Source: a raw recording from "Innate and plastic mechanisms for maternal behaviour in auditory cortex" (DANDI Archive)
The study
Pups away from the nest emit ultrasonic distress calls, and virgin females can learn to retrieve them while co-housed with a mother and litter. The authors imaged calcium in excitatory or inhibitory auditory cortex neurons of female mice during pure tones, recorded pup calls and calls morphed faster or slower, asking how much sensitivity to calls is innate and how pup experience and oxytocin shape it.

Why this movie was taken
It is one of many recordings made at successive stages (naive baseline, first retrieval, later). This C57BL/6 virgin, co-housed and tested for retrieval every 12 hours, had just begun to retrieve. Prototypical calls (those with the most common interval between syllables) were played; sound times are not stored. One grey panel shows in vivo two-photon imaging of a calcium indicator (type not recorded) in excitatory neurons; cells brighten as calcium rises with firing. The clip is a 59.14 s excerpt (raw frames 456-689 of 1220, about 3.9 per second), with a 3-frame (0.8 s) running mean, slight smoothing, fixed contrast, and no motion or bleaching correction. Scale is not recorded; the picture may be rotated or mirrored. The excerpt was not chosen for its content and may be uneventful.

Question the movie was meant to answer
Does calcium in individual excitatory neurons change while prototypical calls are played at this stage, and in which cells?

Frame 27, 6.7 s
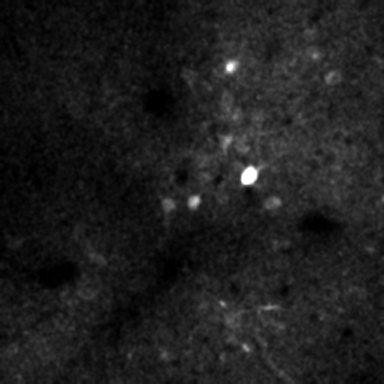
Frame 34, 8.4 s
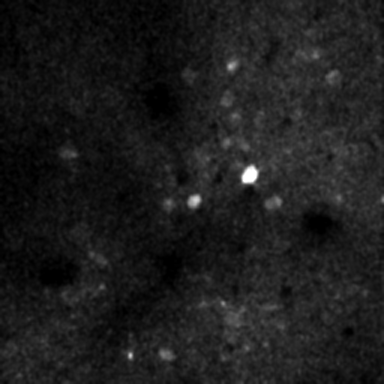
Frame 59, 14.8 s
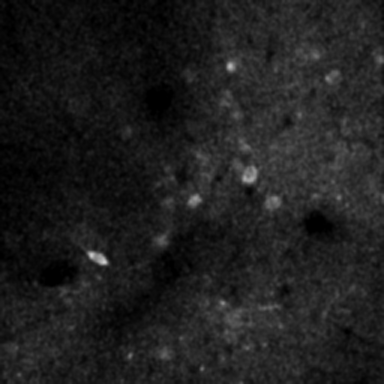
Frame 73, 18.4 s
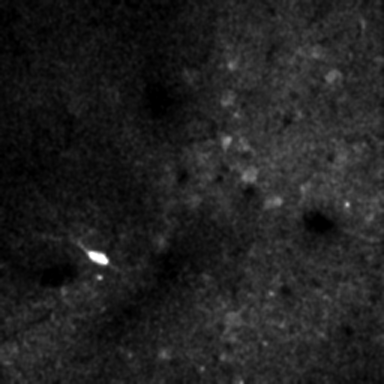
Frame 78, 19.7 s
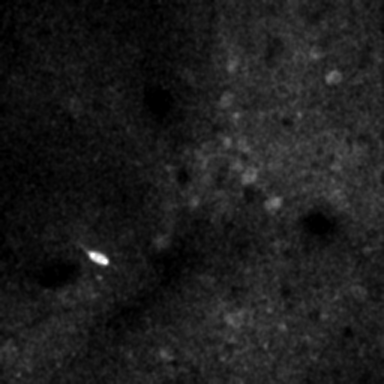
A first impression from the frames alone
The thin-segment neuron flashes at nearly regular intervals. Seen: the segments flash near 7.2, 14.0, 27.1, 40.6 and 54.2 s. The gaps are about 6.8, 13.1, 13.5 and 13.6 s, so the first is close to half of the other three. This looks like one cycle of about 6.7 s with some cycles skipped. Somata such as the central and cluster neurons show no such regularity. Inference: without sound times, regular firing in one unit is the nearest thing here to a trace of a repeated stimulus; a slow intrinsic or arousal rhythm is the alternative. Caution: only five events, the cycle was noticed after the fact, and a faint brightening of the same pieces near 45.6 s does not fit it.

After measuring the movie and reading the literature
One neuron's even flashing was not repeated
Thin pieces of what is probably one nerve cell flashed together five times at nearly even intervals, but smaller flashes break the pattern and it was missing in the one other recording where we found the same pieces, so chance is the likeliest explanation, although a link to the pup calls could not be tested.

The boldest claim that survives is narrow: the regular cycle was absent in the only repeat available (0 of 1 movie). Whether calls caused the flashes is untested, because sound times are not stored.

What is seen: three bright thin pieces, with a tail and a faint companion, brighten together in all 5 listed events. The bright pieces correlate at 0.95-0.96 and nearby background does not. They are probably dendrites of one cell crossing the imaging plane; that is inference. The nearest paper I opened, PMC6974354, found similarly coactive tuft branches in visual cortex, so this adds at most another case.

The five main peaks, at 7.17, 14.08, 27.14, 40.96 and 54.27 s, fit a 6.7 s cycle closely (p = 0.0015-0.008). Allowing for eight separable units that could have been picked, this becomes about 0.02-0.06. That is borderline and counts against calling it plain noise. But the result depends on which flashes count. A sixth at 52.74 s is nearly as large as an accepted one; with six events p is 0.024, with eight 0.03, and with all ten 0.51. Three of eight cycle slots are empty. The contrast with cell bodies is weak: only 2 of 7 named somata had enough events to test, and neither was regular.

In rec_15981039, from the same mouse and stage, the same pieces are visible and again flash together (0.98-0.99), but with gaps of 4.9, 10.0, 15.6 and 4.1 s. Vector strength at 6.70 s is 0.13-0.27. A fixed rhythm of the cell is therefore unlikely. The five events there fit a 5.0 s period weakly (p = 0.04 uncorrected, 0.27 with the sixth), which shows how easily short records suggest cycles. The call set differed, so this one recording cannot exclude a stimulus effect.

I had used the lack of a matching rise in pooled activity as evidence against call-locking. A control withdraws that: artificial 6.7 s responses added to up to 40% of traces were rarely found. A possible 10.2 s call grid was also not established.

Could processing have made it? The 0.8 s running mean cannot create gaps of 7-14 s but may merge close flashes; motion was about one pixel at most. Excerpting matters most: 59 s of a 312 s recording gives five events, and the rest may break or continue the cycle.

I put chance regularity at about 65%, call-locking with failures 20%, an intrinsic or arousal rhythm 12%, artefact 3%. The source paper could not be opened. The full trace with the acquisition log would decide.

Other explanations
1. Call-locked response with failures, about 20%. For: calls were playing; borderline regularity in 1 recording; auditory cortex ensembles vary from trial to trial (PMC12685297). Against: 0 of 1 repeat, though with a different call set. Not directly testable here.
2. Intrinsic cell or arousal rhythm, about 12%. For: same spacing in this minute. Against: a fixed rhythm of the cell is missing in the 1 repeat; whole-field correlation only 0.12-0.20. A state-dependent rhythm is untested (no pupil or movement record).
3. Motion, focus or processing artefact, about 3%. Against: shifts at most about 1 px, background uncorrelated; a 0.8 s running mean cannot create gaps of 7-14 s, though it can merge close events.

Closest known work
Nearest: PMC6974354 (opened, passages). Same: tuft branches of one layer 5 neuron in mouse V1 flash together (mean r = 0.92); here three pieces at 0.95-0.99. Differs: V1, identified cells, no rhythm in the passages read. What is left as new: at most another case of co-flashing processes, in auditory cortex, with cell identity inferred; no rhythm is established.
PMC12685297 (opened, passages): repeated sounds recruit different auditory cortex ensembles. Same: skipped trials would be ordinary. Differs: known tone times.
PMC8387235 (opened, passages): same co-housing paradigm, cortical call responses rising up to retrieval. Differs: tetrodes and photometry; no regular unit in the passages read.
PMC13326863 (not opened, abstract): whisking and auditory cortex, a lead only.

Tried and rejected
Shared 40-frame (10.24 s) call grid: suggested by regions in the main movie and NV50 and by folding (the phase window ranked in the top 2 of 40 in 3 of 6 movies, low in the other 3). Joint shifted-trace test against NV50: p = 0.97 cells, 1.0 neuropil; not established, not excluded, as pooled tests are weak. 2 of 5 segment onsets would fall on it.
Pooled activity at the segments' 6.70-s phase: rank 11 of 67 for cells, 45 of 67 for neuropil. Withdrawn as evidence against call-locking after the injection control failed.
First version of this report: chance at about 80% and 'confirmed' were too strong; lowered after the selection and threshold tests of a check.

